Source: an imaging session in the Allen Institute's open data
# Inhibition in the visual cortex of a mouse that stops working

This mouse worked for about ten minutes, tapered off, and by minute 21 had given up. For the remaining 39 minutes the pictures kept coming while it alternated between restless stepping and spells of complete stillness. That failure of the task exposed something about the inhibitory neurons of its primary visual cortex.

When the animal went still, inhibition changed hands. A large, mostly deeper group of cells went quiet, and a smaller group, mostly near the surface, became more active. The pictures also began to leave an echo, a second beat of activity a quarter of a second after the first. The surprise is that both signs of stillness were also present in the opening minutes, when the mouse was licking for water. The echo was then at full strength, and the cells' activity lay about halfway between restless and still.

## The cells and the experiment

Cortical inhibitory neurons fall into a few families, known from other work. Parvalbumin cells restrain the cell bodies of excitatory neurons, and somatostatin cells restrain their dendrites. VIP cells inhibit somatostatin cells and are inhibited in return. Layer 1, at the surface, holds neurogliaform cells and their relatives, which slowly inhibit the dendritic tips where feedback from other areas arrives.

Here all these families were targeted together with the calcium indicator jGCaMP8s. Two-photon imaging followed 596 cell bodies in eight planes, from 29 to 317 µm deep, under one 400 µm square of cortex, about 9.5 times a second. The cells' molecular identities are unknown, so the group names below describe only what they did. Activity is given as ΔF/F, the fractional rise of fluorescence over baseline.

The mouse, a six-month-old male, stood head-fixed on a wheel. A natural image appeared for 0.25 s every 0.75 s and repeated until it was swapped for another of eight. Licking after a swap earned water. About 4% of flashes were left out. By the protocol, this session introduces a new set of images to a trained animal. Five minutes of grey screen preceded the hour of flashes, and five more followed it, before a short film shown ten times.

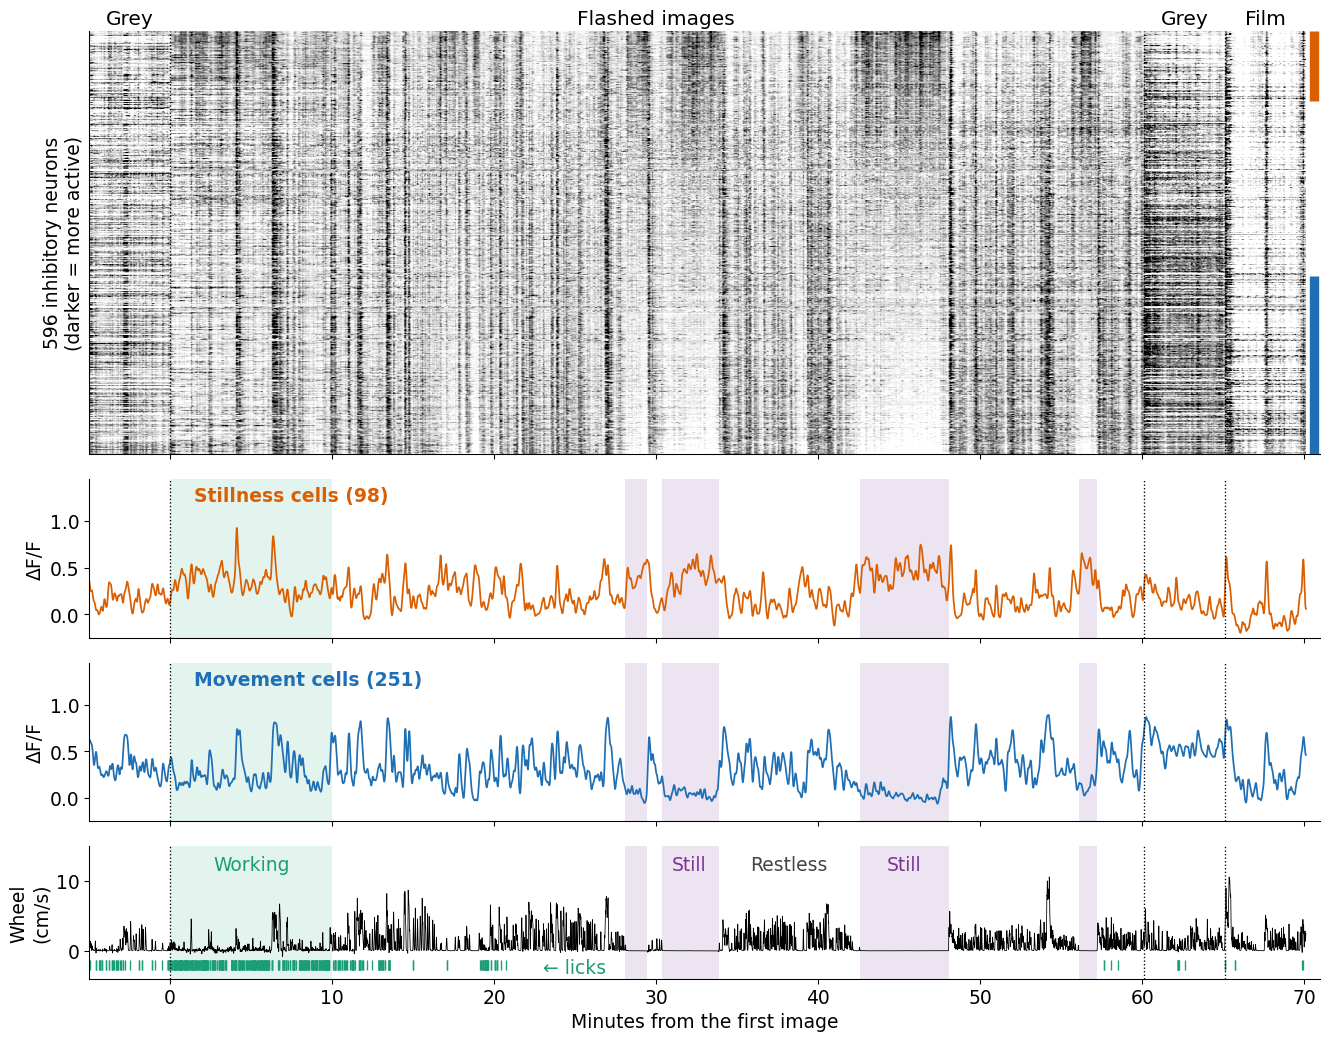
The figure shows the whole session, with cells sorted by their preference for stillness. In the first ten minutes, here called working, the mouse received five free rewards and then caught 17 of 31 changes, though it also licked too early on 84 trials. After minute 21 it caught none of 228. Those later minutes held four still spells, lasting 82, 211, 330 and 70 seconds. The other 27 minutes, called restless, consisted of short bouts of steps averaging only 1.3 cm/s. No pupil or brain-wave measurements were available, so stillness may have been quiet waking or drowsiness.

## 1. Stillness shifts the balance of inhibitory activity toward the surface

In 98 cells (16%), activity was higher during still spells than during restlessness by more than half the cell's standard deviation. These stillness cells rose from 0.18 to 0.45 ΔF/F on average. Another 251 cells (42%), the movement cells, did the opposite and fell from 0.38 to 0.06.

The preferences were stable. Of 89 cells that qualified as stillness cells in the first two spells, 88 rose again in the last two. Of 255 movement cells chosen the same way, 254 fell again. The rise belonged to the cell bodies: their raw fluorescence grew by a median of 7%, while the surrounding mesh of fibres, the neuropil, changed by 0.2%.

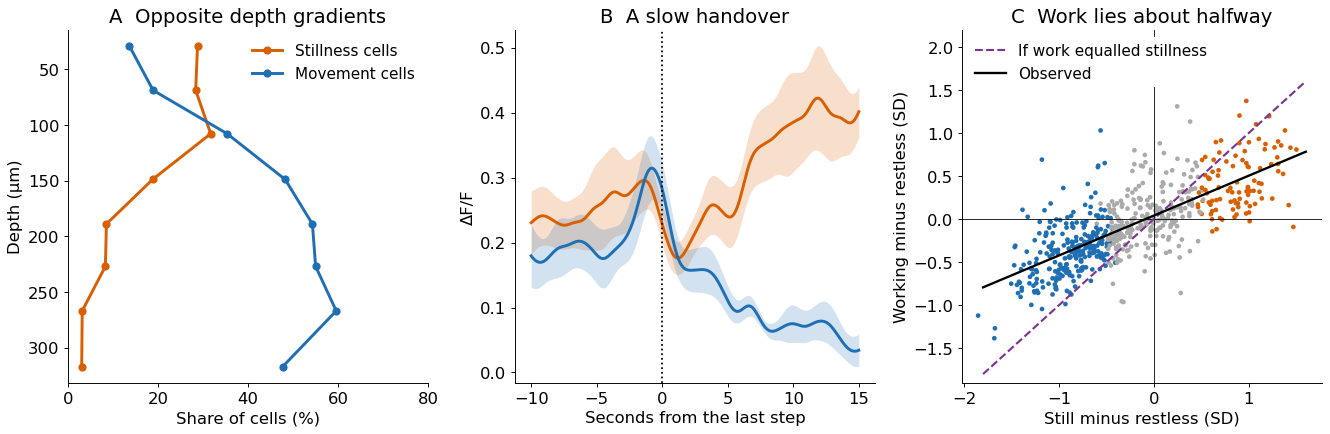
The two groups had opposite depth gradients (panel A). Stillness cells made up 30% of the neurons down to 108 µm, roughly layer 1 and the top of layer 2, but only 3% in the two deepest planes. Movement cells made up 16% of the two shallowest planes and 55% below 180 µm. The net change was a loss at depth: mean activity below 180 µm fell from 0.29 to 0.11, while the upper three planes barely changed (0.21 to 0.23). Within a plane the groups were intermingled, and a cell's preference said nothing about its nearest neighbour's.

The handover was slow (panel B). Across 11 pauses longer than 15 s, movement cells began to fall as soon as the steps ended. Stillness cells first dipped from 0.26 to 0.20, then climbed to 0.40, mostly between the fifth and tenth second. They rose from the dip in 10 of the 11 pauses. Such a delay suggests a gradual change of brain state.

The two groups were not a simple seesaw. Both surged during the most vigorous bouts of walking, and over the hour the average correlation between a stillness cell and a movement cell was zero. Stillness cells were thus least active at intermediate levels of movement.

Other work offers candidates for these cells. In mouse visual cortex, one neurogliaform subtype and the putative layer 1 VIP cells are most active in stationary, oscillating states, while closely related subtypes prefer running (Bugeon and colleagues, Nature, 2022). In auditory cortex, somatostatin cells strongly inhibit layer 1 interneurons (Abs and colleagues, Neuron, 2018). A plausible guess is that the stillness cells include neurogliaform cells, released as arousal fades and deeper inhibitory cells fall silent. If so, the dendritic tips would remain inhibited at rest, but by a different source.

## 2. The working circuit lay about halfway between restless and still

One might expect the three states to run in order from still through restless to working. Instead, working fell between the other two. Cells that gained activity in stillness tended to gain it during work, and cells that lost it in one lost it in the other (panel C above). Across all cells the two shifts, each measured against separate stretches of restlessness, correlated at 0.73, or 0.51 if slow drifts in brightness are left in. The shift during work was about half as large, and 60% of cells stayed closer to their restless level than to their still one.

The working mouse walked little, but that explains only part of the likeness. With wheel movement matched, the fall in movement cells shrank by half. Yet stillness cells averaged 0.31 during work and 0.16 during restlessness, and 96 of the 98 were higher during work. The correlation across cells remained 0.68.

One reading is that a mouse waiting to lick holds a quiet posture with moderate arousal, and that its visual cortex follows this bodily state more than the task. But work also coincided with the first minutes of new images, and the two cannot be separated here. Stillness cells faded from 0.37 in the first five minutes to 0.26 in the next five. A brief return to licking around minute 20, which earned two rewards, did not restore them (0.19). Licking may therefore not be enough, and novelty may have contributed.

## 3. In stillness and in work, images left an echo

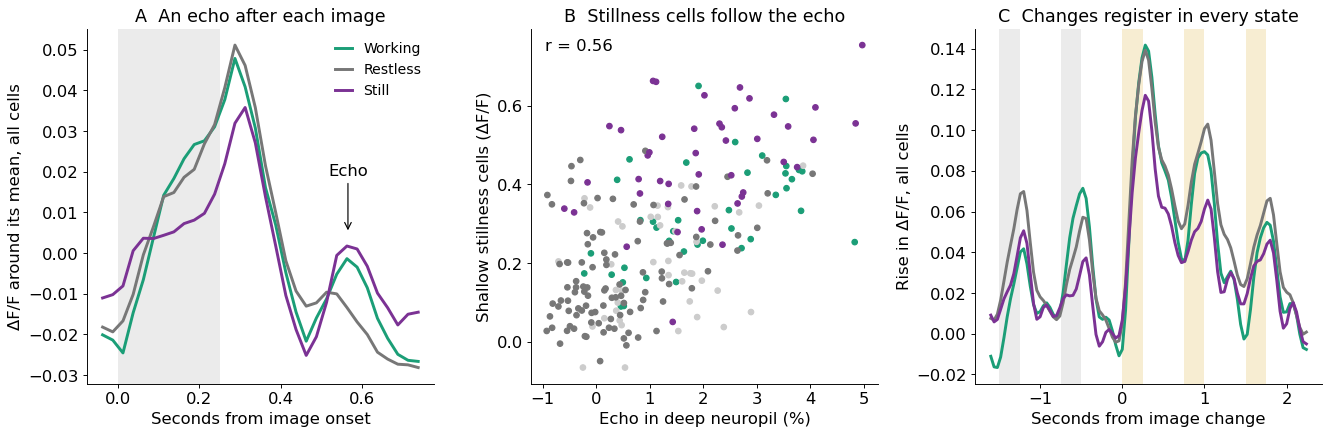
Population activity began to rise within about 50 ms of an image's onset and peaked near 0.30 s, just after the image vanished. In the restless mouse it then decayed with only a slight shoulder. In the still or working mouse it fell to a trough at 0.46 s and rose to a second peak at 0.56 s, on a blank screen (panel A). The spacing of the peaks corresponds to about 4 cycles per second.

The echo was small. Its tip stood about 0.02 ΔF/F above the neighbouring troughs in both stillness and work. Averaged over its width it measured 0.011, against 0.002 in restlessness, with standard errors of 0.001 to 0.002. It appeared in all eight planes. During stillness it was individually detectable in 29% of all cells and 46% of stillness cells.

It required a preceding image, since none followed an omitted flash. It did not require licking or stepping, since it was just as large (0.012) after working flashes with neither. Movement did seem to suppress it: even in the restless state it partly returned (0.007) between bouts of steps.

The echo and the stillness cells waxed and waned together (panel B, where each dot is about 15 s, coloured by state, with the remainder pale). Its size in the deep neuropil predicted the activity of shallow stillness cells with a correlation of 0.56. Shifting the two records against each other never produced more than 0.26, and allowing for wheel speed left about 0.4.

Visual stimuli are known to trigger 3–5 Hz oscillations in mouse visual cortex (Einstein and colleagues, Journal of Neuroscience, 2017), and this rhythm has been tied to the loop between thalamus and cortex (Nestvogel and McCormick, Neuron, 2022). The echo may be one beat of that rhythm, a rebound after the trough that follows the image. But only one extra beat was clear, and two of the eight images produced little or none in stillness. The spacing also equals the length of a flash, so a delayed response to the image's disappearance could look the same.

## 4. The cells kept reporting changes that the mouse ignored

A new image evoked 3.4 times the response of the repeat just before it, 0.124 against 0.036 ΔF/F. This preference was nearly one-sided: 446 cells (75%) responded reliably more to the change, and a single cell reliably less. The extra activity was largely gone by the third flash of the new image.

Giving up made almost no difference (panel C above). The change response was 0.130 during work, 0.129 during restlessness and 0.105 during stillness. It showed no trend over the hour. In the first 21 minutes it was the same for the 24 changes the mouse caught as for the 62 it missed (0.134 and 0.130).

On held-out trials, the population's response to a single flash distinguished a change from a repeat 90% of the time during work and 87% after the mouse had quit, where chance is 50%. Stillness did blur the picture somewhat. It halved the response to repeats relative to restlessness, and the identity of a repeated image could be read on 68% of flashes, against 81% when restless and 12.5% by chance.

The likely mechanism is adaptation specific to each image. Repetition weakens the excitatory pathways in use, and a new image arrives through fresh ones. That needs neither reward nor attention. Whatever ended the mouse's performance, it was not a loss of the change signal in these cells.

## 5. Inhibitory activity was dense and shared

The first flash of any one image excited between 42% and 73% of the cells, and the median cell responded to five of the eight images. On a sparseness scale where 0 means equal responses to all images and 1 means a response to only one, the median cell scored 0.27 for first flashes and 0.38 for repeats.

Single cells fluctuated continuously, with little of the silence and rare bursting typical of excitatory neurons. The median skewness of their activity, a measure of how much rare peaks dominate, was only 0.57. Large transients, more than four times the noise, came about 2.4 times a minute in the median cell and lasted 1.5 s at half height. These are presumably episodes of raised firing, each containing many spikes. On a timescale of about a second, 88% of cell pairs were positively correlated, with a median of 0.27 (0.17 within still spells).

This fits interneurons that pool many differently tuned excitatory neighbours and share modulatory input. It may also explain how a change of state can move more than half the population at once.

## 6. A response to missing images grew within minutes

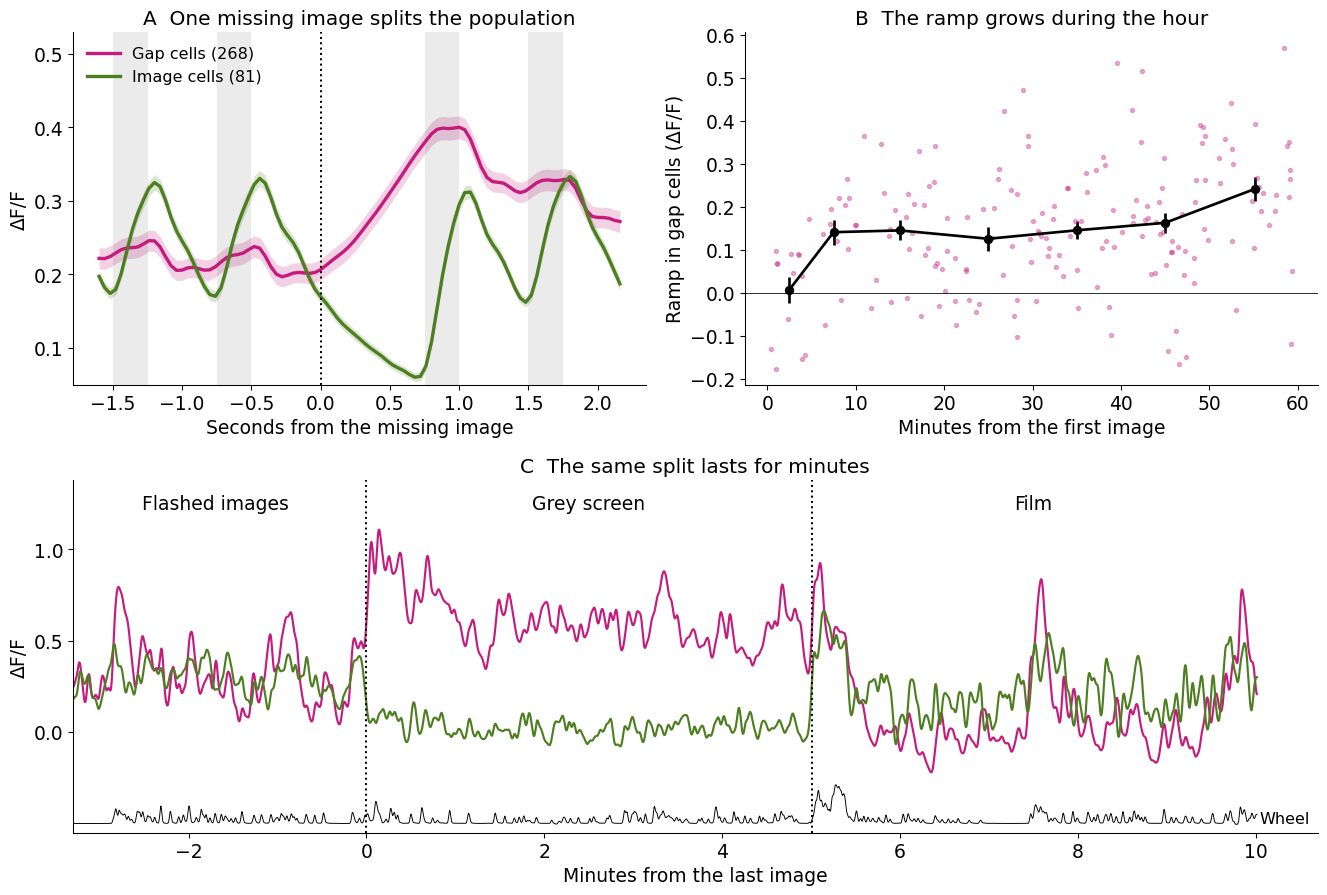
An omitted flash divided the population in a second way (panel A). In 268 cells (45%), the gap cells, activity climbed steadily through the blank, gaining 0.15 ΔF/F before the next image arrived. The ramp was as large when the mouse neither stepped nor licked (0.14). In 81 flash-driven cells (14%), the image cells, activity simply sank. This division cut across the first: the gap cells included 130 movement cells and 31 stillness cells.

Gap cells occurred at every depth. Image cells were concentrated deep, making up 34% of the deepest plane and 8% of the upper three. They also carried more about the picture. Sixty image cells identified a repeated image on 54% of flashes, and sixty gap cells on 28%.

The ramp was weak and erratic at first (panel B). Over the 14 omissions of the first five minutes it averaged 0.01 ± 0.03, with nine small rises offset by five falls. It reached 0.14 in the next five minutes, stayed near that level until minute 50, and was 0.24 in the last ten minutes. Cells chosen only from the middle of the session showed the same growth.

State mattered too, since the ramp was weaker when stillness cells were active, as they were early in work. But its growth survived allowing for their activity, for movement and for licking, and it was present within the restless periods alone (rank correlation with time, 0.37).

Across separate sessions, VIP cells are known to ramp during omissions of familiar images and hardly at all with novel ones (Garrett and colleagues, eLife, 2020). Many gap cells may be VIP cells, though 45% is too large a share for that family alone. The image cells behave as somatostatin or parvalbumin cells might. This session suggests that the familiar pattern can begin to appear within ten minutes of meeting new images.

The simplest mechanism would be that image cells tire and release the gap cells. The recording argues against this. Image cells responded no less in the last ten minutes than in the first (0.13 against 0.11), and their dip during omissions stayed at 0.16. A growing excitatory drive to gap cells, or weakening inhibitory synapses onto them, would fit better. Both are guesses.

## 7. The ramp looks like the start of a lasting response to a blank screen

A ramp during a missing image invites the idea that the cells are signalling a violated expectation. The end of the task offers a test, because the blank then went on for five minutes (panel C).

Gap cells rose from about 0.30 during the last restless minutes of flashes to 0.82 in the first minute of grey. In the fifth minute they were still at 0.53, long after any expectation of the next flash should have lapsed. Image cells fell to baseline and stayed there.

The film reversed this. After its first half minute, during which the mouse walked and both groups were active, gap cells averaged only 0.07 and image cells 0.21. Of the 268 gap cells, 260 were more active on grey than during the film, as were about three quarters of the cells in neither group. The wheel moved about equally in both periods (0.85 and 0.92 cm/s). Across all cells, the response to one missing flash predicted the preference for grey over film, with a rank correlation of 0.60.

Gap cells therefore seem to be cells that sustained visual input holds down, and the omission ramp is probably the first second of their recovery. This agrees with the known preference of VIP cells for weak stimuli and their suppression by high contrast (Millman and colleagues, eLife, 2020). It does not exclude an effect of experience. Gap cells were more active on the closing grey screen than on the opening one (0.62 against 0.41), though the mouse also moved more by then.

## What the session suggests

In this one mouse, two influences shaped which inhibitory cells were active. The presence of a picture set image cells against gap cells within a second. The animal's state shifted the balance between deeper and superficial cells over about ten seconds, and with it the tendency of the circuit to echo. The response to a new image rode on top of both and scarcely depended on whether the mouse used it.

Optical accidents are unlikely to explain these patterns. The focal planes ended within about 2 µm of where they began, the state effects reversed repeatedly, and cells lying above one another in neighbouring planes were only slightly more alike than other nearby pairs. The main unknown is identity. If the stillness cells prove to be neurogliaform cells, their inhibition of the dendrites that receive feedback would be strong when this animal rested, and also raised when it first set to work.

